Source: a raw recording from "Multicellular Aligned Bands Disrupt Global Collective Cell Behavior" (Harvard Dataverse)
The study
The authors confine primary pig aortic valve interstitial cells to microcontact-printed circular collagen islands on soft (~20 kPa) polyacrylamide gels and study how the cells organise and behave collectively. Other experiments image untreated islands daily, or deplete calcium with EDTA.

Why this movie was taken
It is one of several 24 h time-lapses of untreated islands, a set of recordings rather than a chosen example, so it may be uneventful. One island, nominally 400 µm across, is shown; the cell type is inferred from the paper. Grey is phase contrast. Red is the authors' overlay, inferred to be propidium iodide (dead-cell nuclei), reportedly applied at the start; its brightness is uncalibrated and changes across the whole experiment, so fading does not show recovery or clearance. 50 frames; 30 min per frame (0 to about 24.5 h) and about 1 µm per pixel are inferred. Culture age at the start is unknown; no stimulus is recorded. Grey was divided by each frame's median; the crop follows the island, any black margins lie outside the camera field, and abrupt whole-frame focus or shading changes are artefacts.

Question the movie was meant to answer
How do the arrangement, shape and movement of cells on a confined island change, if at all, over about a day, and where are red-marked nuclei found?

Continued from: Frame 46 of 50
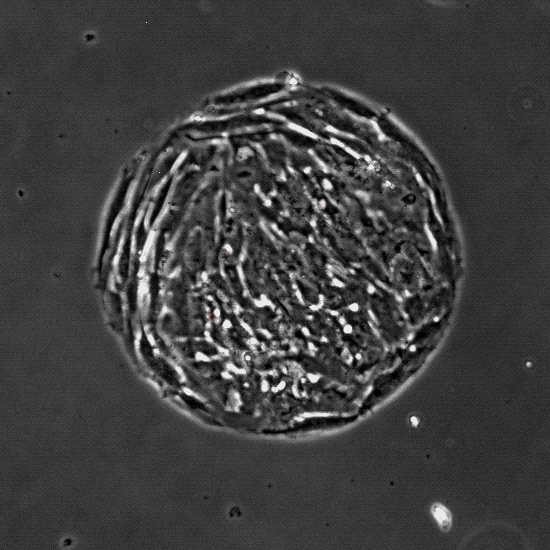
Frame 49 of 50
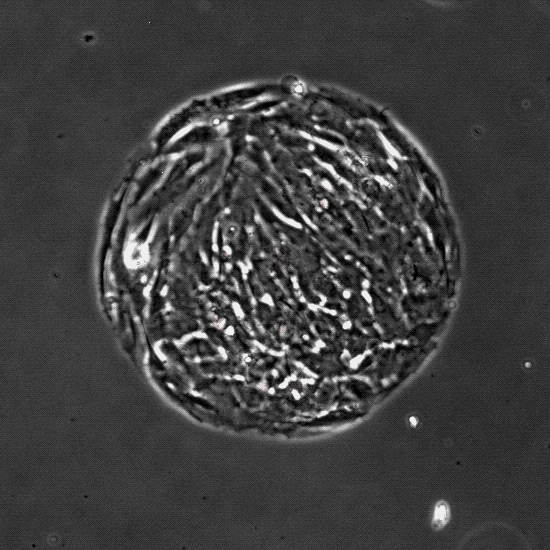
Living cells are reopening the upper-left arch, so the fan now reaches closer to the rim. Over 1.5 hours the steep left-hand strands shorten and tilt by roughly 10°, and flat cells and spindles slope away from the apex opposite the diagonal bundle, like a herringbone. The inner arch strand that capped them fades within an hour. Cells there have probably turned toward their interior neighbours rather than the boundary, so the mismatch persists, and the continuous left band I described was temporary. Sliding along the left rim has meanwhile slowed to little net movement. The straight seam below the apex gives way to one bending into the left-hand group, while a curved spindle appears along the bundle.

In the last half hour, a left-rim cell becomes a large, bright, unmarked body with a tapered process. Mitotic rounding is likely, but retraction is possible, and it has not pinched in two.

In the lower left, bright, branching borders lengthen, probably as cells retract or re-spread. Faint marked nuclei stay beside their debris, showing that local rearrangement need not carry it along.

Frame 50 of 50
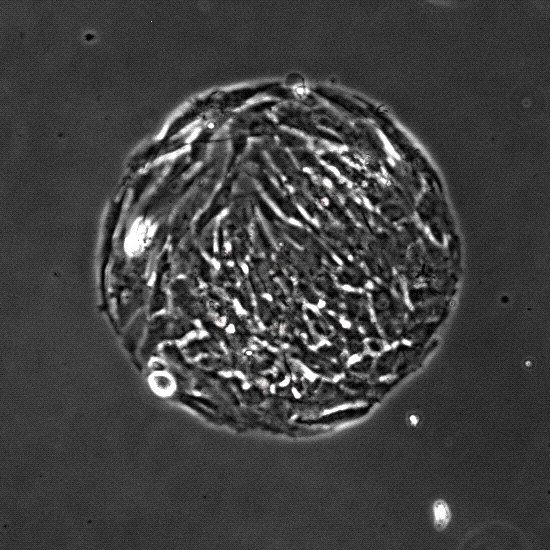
Cell rounding continues to the end, while neighbours keep the fan in place. Within half an hour the left-rim cell loses its tapered process and becomes a compact, bright oval with a streaked surface. Mitotic rounding with surface blebbing fits, but early death or loosening is possible, and no cleavage is clear. At the lower-left rim, a large ring-like sphere appears with a smaller one attached. It may be a blebbing mitotic cell, but the unequal sizes are poor evidence for division, and a loosely attached or newly settled cell would look similar.

Around the apex, spindles still slope apart as a herringbone, with a clearer strand running toward the upper-left rim. Along the bottom, a long spindle follows the boundary. Over the day, then, living cells divided, changed neighbours and slid along the rim without removing the alignment mismatch. The faint propidium iodide signal remains with interior debris, mostly where nuclei were marked at the start; without calibrated dye it cannot exclude later deaths elsewhere.

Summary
Valve interstitial cells grip the printed collagen, crawl and divide, while bare gel confines them. Neighbours and the boundary probably guide their alignment. At 0 h, spindles already follow the rim and a diagonal bundle crosses the interior. Over the first 6 h, cells change neighbours and dead nuclei move unequally, so the island does not rotate as a unit. Cells round, pinch in two and flatten back into the layer, most often at about 6–12 h, with clear divisions again at 20–21.5 h. Crowding therefore does not stop proliferation.

Cells of the rim slide counterclockwise past an interior with no net rotation. The right and upper rim move at several micrometres per hour early on. At about 14–20 h the left and upper rim stream faster, with edge spindles moving roughly 25–35 µm per hour, and by 23–24 h the left rim has slowed. Steep left-hand cells meet the bundle at an apex near the top from the first hours; sharper focus from 12.5 h makes it clearer. The innermost strands arching over it strengthen, break at about 19–19.5 h, re-form and open again by 24 h, leaving a herringbone. Short rim notches and ragged edges re-cover. At 24.5 h the disc is still covered and the mismatch remains.

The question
The movie answers it partly. The large-scale arrangement persists: the rim band stays aligned and the bundle keeps its angle to within about 10° (frames 1–50), while individual cells slide, turn, round and re-spread. Movement is not random at the edge: it has a lasting counterclockwise bias (frames 5–13, 26–46). The whole disc does not rotate.

Early propidium iodide marks about 13 nuclei, all inside the rim band and many in the lower, debris-rich interior (frames 1–16). After fading, faint signal returns at most of the same places and stays there (26–50), so these dead nuclei probably remain lodged rather than being cleared. A few in the upper interior were moved by neighbours, and one was drawn out and apparently split (7.5–8.5 h). Later deaths cannot be counted or placed, because the dye fades and may miss them. The 12.5 h refocus limits comparison of fine cell shape and of how easily rounded cells are seen, and one island cannot show what is typical.

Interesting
1. Division axes tend to follow existing alignment: twelve doublets lie on average about 18° from the local direction, where random axes would give 45°, although one right-interior pair lies well off it. Neighbours and boundary may orient spindles, so that proliferation maintains the pattern. Confidence is moderate, with few events and hand-placed axes. Test: label chromatin, measure more division angles, and inhibit myosin.

2. The apex survives division, neighbour exchange and rim streaming. In other spindle-shaped cells confined to a disc, boundary alignment leaves two half-integer defects at reproducible positions (PMC8767198); the apex and the place where the bundle meets the lower-right rim could be such a pair. I am confident that the apex persists, less so of the cause, since a slowly relaxing remnant of seeding would look similar. Test: map orientation in many islands for several days, varying island shape.

3. The rim slides one way. Two other untreated islands of this dataset show a net edge drift of the same handedness, so cells may share a chiral bias. Confidence is high for the sliding here, low for a shared handedness from three islands. Test: track nuclei in many islands and disturb actin or myosin.

